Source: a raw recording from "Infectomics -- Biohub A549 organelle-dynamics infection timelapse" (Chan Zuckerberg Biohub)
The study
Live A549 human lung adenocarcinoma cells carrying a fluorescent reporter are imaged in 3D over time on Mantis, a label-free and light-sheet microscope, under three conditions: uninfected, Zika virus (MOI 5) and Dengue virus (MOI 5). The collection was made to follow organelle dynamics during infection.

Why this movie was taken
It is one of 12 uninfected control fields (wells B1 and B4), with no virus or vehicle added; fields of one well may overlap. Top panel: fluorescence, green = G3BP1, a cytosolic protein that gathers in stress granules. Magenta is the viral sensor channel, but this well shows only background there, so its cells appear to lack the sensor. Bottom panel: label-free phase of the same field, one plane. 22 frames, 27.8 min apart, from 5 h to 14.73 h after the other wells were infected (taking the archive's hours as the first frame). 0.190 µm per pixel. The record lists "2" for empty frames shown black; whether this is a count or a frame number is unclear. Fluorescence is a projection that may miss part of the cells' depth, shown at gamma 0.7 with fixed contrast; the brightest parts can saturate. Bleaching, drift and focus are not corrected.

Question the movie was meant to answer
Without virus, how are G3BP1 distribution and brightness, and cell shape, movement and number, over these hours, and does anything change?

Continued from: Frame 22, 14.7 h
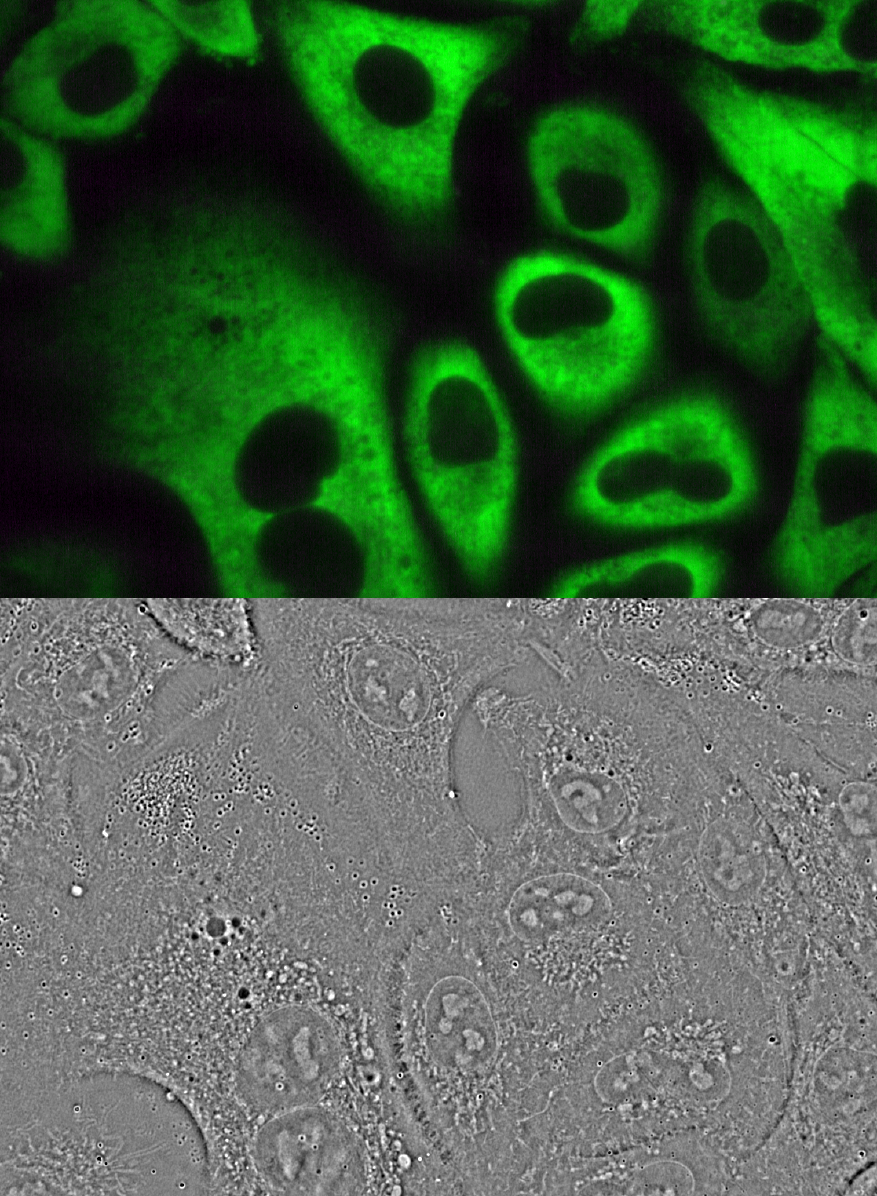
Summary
G3BP1 is an RNA-binding protein that condenses with stalled mRNAs into stress granules; here it stays dispersed in cytoplasm and out of interphase nuclei. Two rounded cells, probably recent daughters, flatten by 5.9 h. A spread cell's nucleus becomes round without growing by 7.3 h; by 7.8 h the cell rounds, its nuclear envelope apparently breaks down and G3BP1 mixes through its body. Two daughters appear by 8.2 h, exclude G3BP1 from re-formed nuclei by 8.7 h, and have re-spread by 10.6 h. A border cell rounds by 13.8 h, blebs at 14.3 h and re-spreads by 14.7 h, very probably a second division.

Meanwhile the huge cell advances its lamella, bridging part of the open ground by 7.8 h, and its second nucleus comes mostly into view by 10.6 h. Its droplets gather and scatter repeatedly, while small G3BP1-free bodies seen near the margin from 10.1 h move inward. A 5 µm vacuole appearing by 11.9 h follows them, shrinking to about 3.5 µm by 14.7 h. A neighbour narrows at 10.6 h, then re-spreads by 11.9 h. By 14.7 h the main clear remnant of the central gap is a small oval.

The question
The movie answers this partly. G3BP1 stays diffuse from 5.0 to 14.7 h, including through mitosis (7.8–8.7 h), with no visible stress-granule response. A few tiny puncta never grow; the one above the bilobed nucleus fades after 13.3 h. Shape changes clearly through rounding, re-spreading and gap filling (5.0, 7.8, 10.6 and 14.7 h), while the compact nuclei move only about 10 µm or less. One division is filmed, a second is probable and no death is seen, but cells crossing the borders prevent a net count. Brightness is unresolved: two compact cells dim by about a quarter to a third and the brightest, clipped at first, by at least a fifth, while the triangular cell hardly changes. Bleaching, spreading and sampled depth could explain that, and other fields of this well dim too. One field cannot represent all controls.

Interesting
1. The brightest compact cell's nucleus goes from lobed (5.0 h) to oval (7.8 h) to indented beside granular organelles (10.6–14.7 h). The compact cells' nuclear profiles also enlarge by about a quarter to a third, through growth, flattening or sampled depth. Centrosomal or Golgi-region forces may shape the indentation. The reshaping is well supported, its cause speculative. Test: label centrosome, Golgi and lamin, then perturb microtubules or dynein.

2. The huge cell's vacuole moves inward while shrinking (11.9–14.7 h), as a maturing macropinosome would. Confidence is moderate, because its birth was not resolved and focus may affect its size. Test: load fluorescent dextran, label Rab5, Rab7 and LAMP1, and inhibit dynein or PIKfyve.

3. Small puncta around bright cells at 5.0 h are scarcely visible by 14.7 h, but one about 1 µm across holds its place beside the bilobed nucleus until 13.3 h. They could be small G3BP1 assemblies, the centrosome region, or protrusions and debris. Confidence is low, since bleaching or depth could hide them. Test: stain endogenous G3BP1, poly(A) RNA, DCP1A and a centrosome marker over time, with arsenite and cycloheximide controls.

